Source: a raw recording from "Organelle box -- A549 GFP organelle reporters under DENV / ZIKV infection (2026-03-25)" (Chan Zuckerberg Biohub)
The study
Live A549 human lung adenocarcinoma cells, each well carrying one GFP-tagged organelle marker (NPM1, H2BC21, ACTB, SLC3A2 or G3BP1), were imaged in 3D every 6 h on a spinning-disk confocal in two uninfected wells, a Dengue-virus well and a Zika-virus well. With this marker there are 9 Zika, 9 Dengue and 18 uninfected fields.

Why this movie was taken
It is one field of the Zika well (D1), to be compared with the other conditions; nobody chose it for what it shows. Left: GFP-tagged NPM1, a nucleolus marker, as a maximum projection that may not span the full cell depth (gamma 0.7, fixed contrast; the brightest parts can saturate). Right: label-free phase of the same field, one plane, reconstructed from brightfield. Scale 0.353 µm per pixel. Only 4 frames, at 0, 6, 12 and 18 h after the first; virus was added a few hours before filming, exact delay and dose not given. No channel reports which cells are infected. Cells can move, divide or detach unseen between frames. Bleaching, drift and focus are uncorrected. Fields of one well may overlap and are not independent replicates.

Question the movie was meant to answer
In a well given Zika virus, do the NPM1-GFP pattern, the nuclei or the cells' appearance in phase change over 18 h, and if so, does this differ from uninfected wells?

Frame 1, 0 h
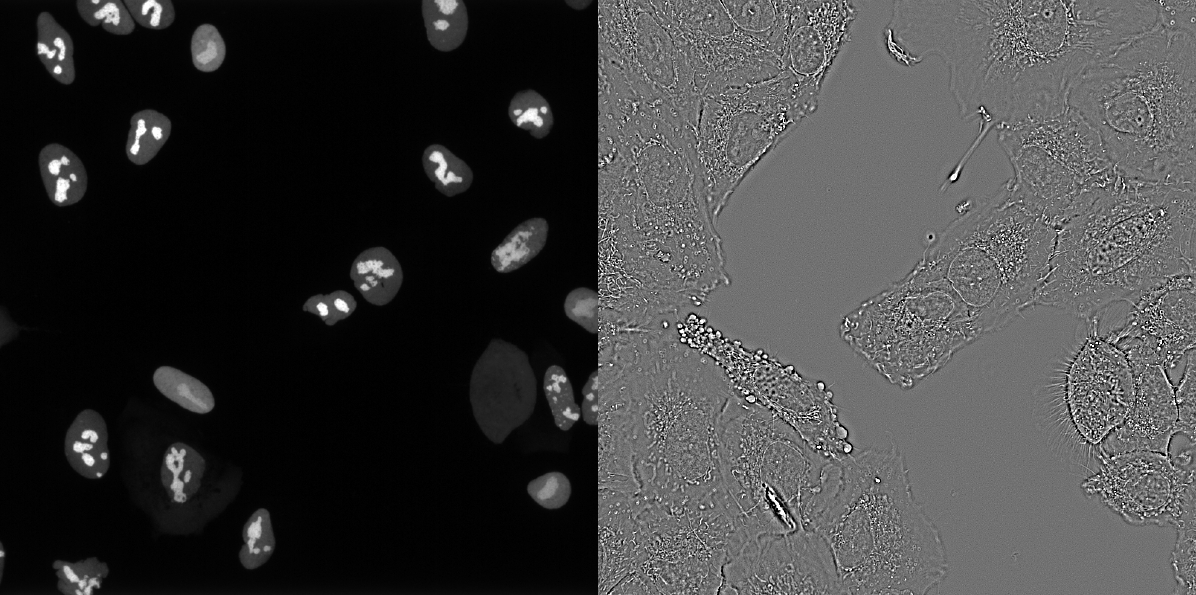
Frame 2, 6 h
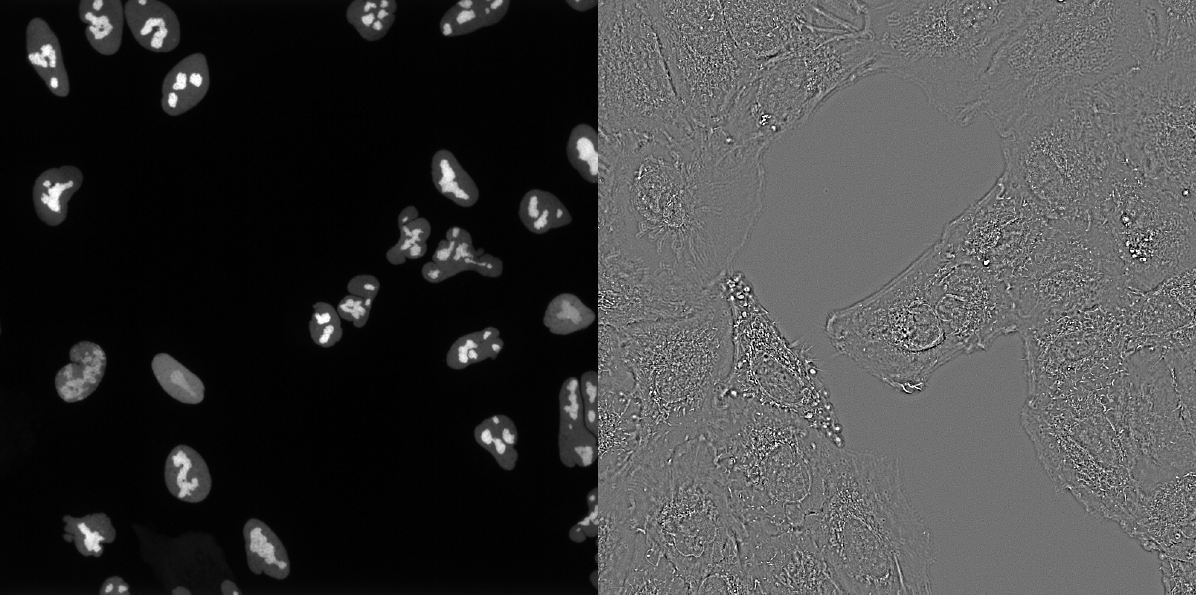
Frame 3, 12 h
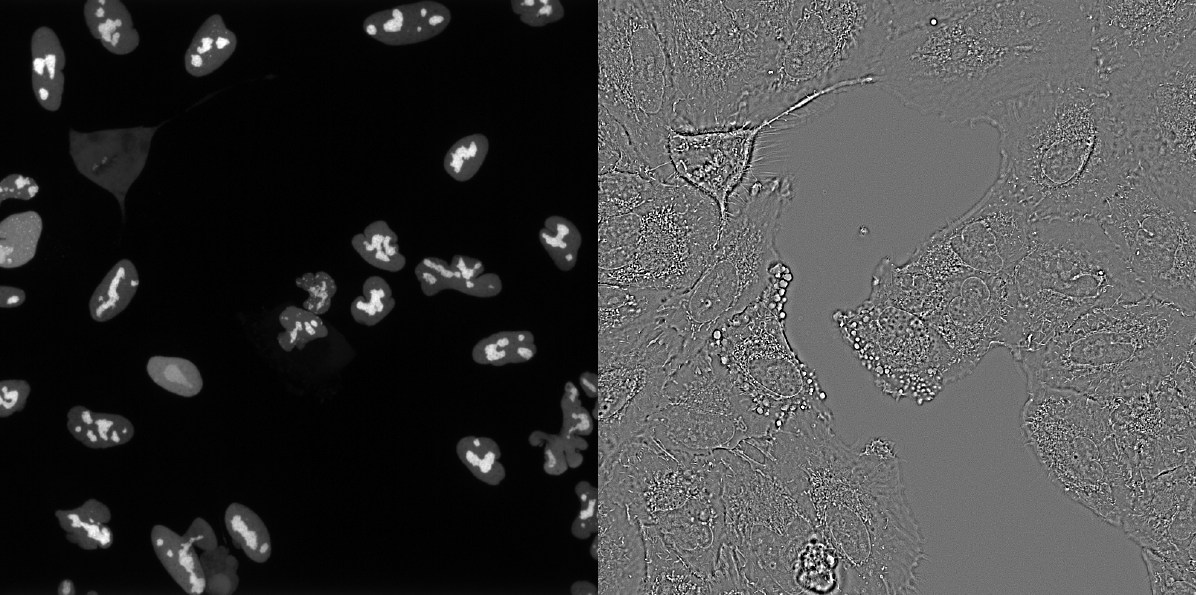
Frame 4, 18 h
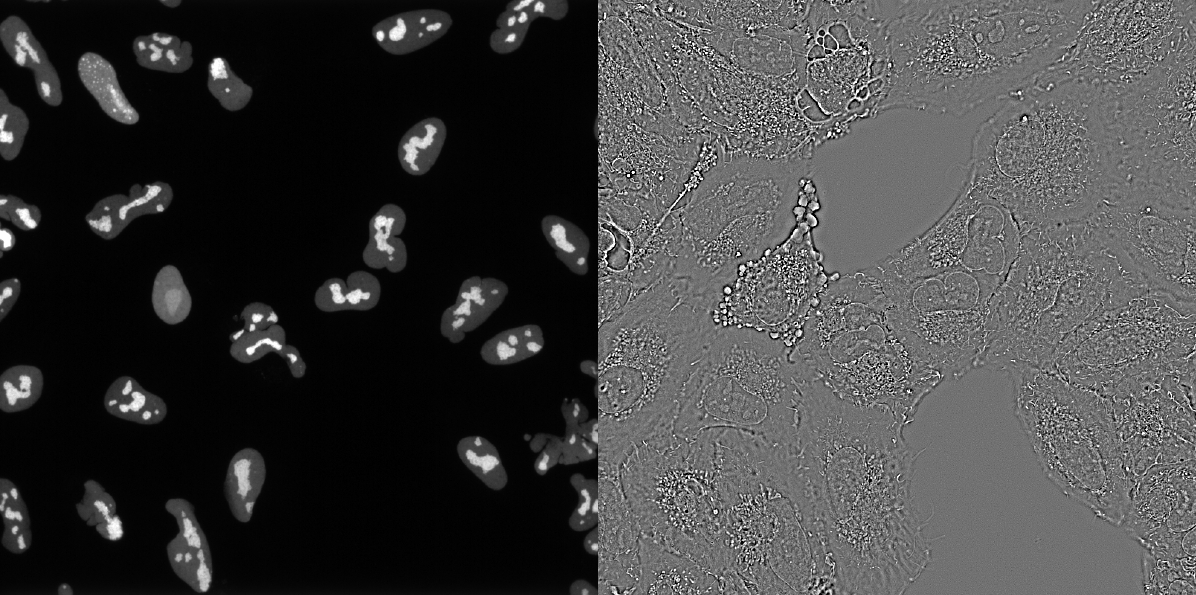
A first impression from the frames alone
Large clear compartments around a small nucleus with NPM1 massed at one pole. Frames: at 18 h large, sharply bounded clear compartments surround a cell whose small nucleus has very bright NPM1 at one end; no similar cell is obvious earlier in this field. Established: Zika can cause ER-derived vacuolation (PMC6971992). Inference: candidates are swollen ER or macropinosomes, fluid-filled gaps beneath or between cells, or membrane blisters. If the compartments lie beside the nucleus they could push it and its nucleolus aside. The same form in another Zika field and not in three uninfected ones makes this the best virus lead, but all Zika fields share one well.

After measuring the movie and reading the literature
Two cells beside clear pockets, cause unknown
In the last picture of one Zika-well field, two cells lie beside large clear pockets, and one of them has its nucleolus at one end of the nucleus, but whether the pockets are inside the cells and whether the virus is responsible were not tested.

What is missing comes first: no test here can show where the pockets lie or whether the virus made them. There is no infection marker, membrane dye, dextran, ER label or z-stack, and frames are 6 h apart.

What is seen is one cell in 1 of 24 frames from six movies. At 18 h it is ringed by roughly ten clear, sharply walled compartments not visible there earlier; six measure about 13-62 µm². Its NPM1 lies at one pole, 0.81 nuclear radii off-centre, first of 266 filtered nucleus observations and still first of 311 with another threshold. The nucleus is not notably small (26th percentile), and NPM1 enrichment is ordinary (5.58 against median 5.53). A second, edge-cut cell in the same frame also sits beside clear chambers, but its nucleolar position cannot be measured.

It did not repeat in five other movies, two of them Zika. The detector misses the second cell, the target frame is the sharpest of its movie, and one uninfected movie is much softer, so absences are weak evidence. A sharper Zika_6 frame shows none. Zika_2 could not be opened.

Eccentric nucleoli first seemed commoner in Zika fields (7/145 against 0/121), but with a per-nucleus threshold this became 3/162 against 0/149, p=0.25, all three in this field. Two of those three have no recognised pocket ring, so pockets are not the only route to an eccentric nucleolus.

Position at the rim of the granular body suggested gaps between cells. Against that, pocket interiors have texture SD 13-36 in six of seven discs, whereas true gaps read 4-6. Wall ringing weakens this test and the second cell's chamber is intermediate (9.1). Inference: internal vacuoles about 42%, covered pockets between cells about 33%, entosis about 14%, blisters about 9%, artefact about 2%. Phase is one filtered plane and GFP a projection, so true depth relations are unknown.

Zika-induced ER vacuolation is known (PMC6971992), and most virion-positive neural progenitors had vacuoles (PMC9555206). A549 cells also vacuolate after a drug (abstract). The reported Zika effect on NPM1 is loss of nucleolar signal (PMC5709411), not seen in this cell. No paper accompanies the data.

Deciding test: dextran, membrane dye, ER marker and viral antigen in the same cells, with z-stacks, in replicate wells.

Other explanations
1. Fluid pockets between a contracted or wedged cell and its neighbours, possibly covered by thin cytoplasm, about 33%. For: rim-only position; second cell looks like a body beside a chamber; gaps that later vanish in Zika_4 and fibre-bridged gaps in an uninfected well. Against: interior texture unlike open gaps; polygonal foam.
2. Entosis (one cell fully inside another), about 14%. For: compact bodies beside chambers. Against: no clear crescent-shaped neighbour nucleus; host membrane not visible.
3. Surface blisters, about 9%. Against: common blebs here are small and bright-filled.
4. Imaging artefact, about 2%. Against: walls match the nuclear outline in GFP.
Why NPM1 is at one pole: pushed by adjoining compartments, or chance position; untested. The only whole cell with pockets is also the most eccentric nucleus, but that is one case chosen afterwards. Eccentric nuclei without pockets exist in this field: offset >0.5 at fixed threshold in 5/51 here, 2/94 in other Zika fields, 0/121 Dengue plus uninfected. With a per-nucleus threshold this shrinks to 3/57 here (target and two others), 0/105 in other Zika fields and 0/149 elsewhere; Zika versus rest p=0.25, and observations are not independent. So no virus association is shown.

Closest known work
Nearest: PMC6971992 (opened), review citing Monel 2017: extensive ER-derived vacuoles in Zika-infected cells, then paraptosis-like death. Same: large clear compartments after Zika exposure. Differs: infection and ER origin established there, neither here. Left as new: at most the pairing of pockets with a displaced nucleolus, in one cell.
PMC9555206 (opened): 217 of 247 (88%) virion-positive neural progenitors had vacuoles. Same: vacuoles. Differs: cell type, EM, most infected cells rather than one or two in a field.
PMC9431523 (opened): Zika cytopathic effect in A549 by impedance and light microscopy. Same: virus and cell line. Differs: passages read do not describe vacuoles.
PMC5709411 (opened): Zika lowers nucleoplasm-normalised nucleolar NPM1 by about 40% in neural progenitors. Differs: ratio here is ordinary; only position is odd.
PMC10907354 (opened): entosis, inner cell in a large vacuole, crescent host nucleus. Differs: no clear crescent here.
PMC9267113 (abstract only): drug-induced macropinosome-type vacuoles in A549. Same: cell line, clear vacuoles. Differs: drug, no virus.

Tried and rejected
My earlier preference for open intercellular gaps was lowered after the texture test with true gaps as positive control. An apparent excess of eccentric nucleoli in Zika fields (7/145 against 0/121) shrank to 3/162 against 0/149, p=0.25, when each nucleus got its own threshold: partly a fixed-threshold effect in dim nucleoli. An uninfected outlier (0.82) was a large outline (3676 px) and was excluded by the size and shape filter. Two lumen detectors missed the target, a watershed was unspecific, one script crashed, one texture threshold rejected the target; none of those negatives is used. Lineage from summed GFP was inconclusive (136,001 in the likely 12 h nucleus, 101,473 at 18 h; a second nucleus competes). Zika_2 could not be opened.

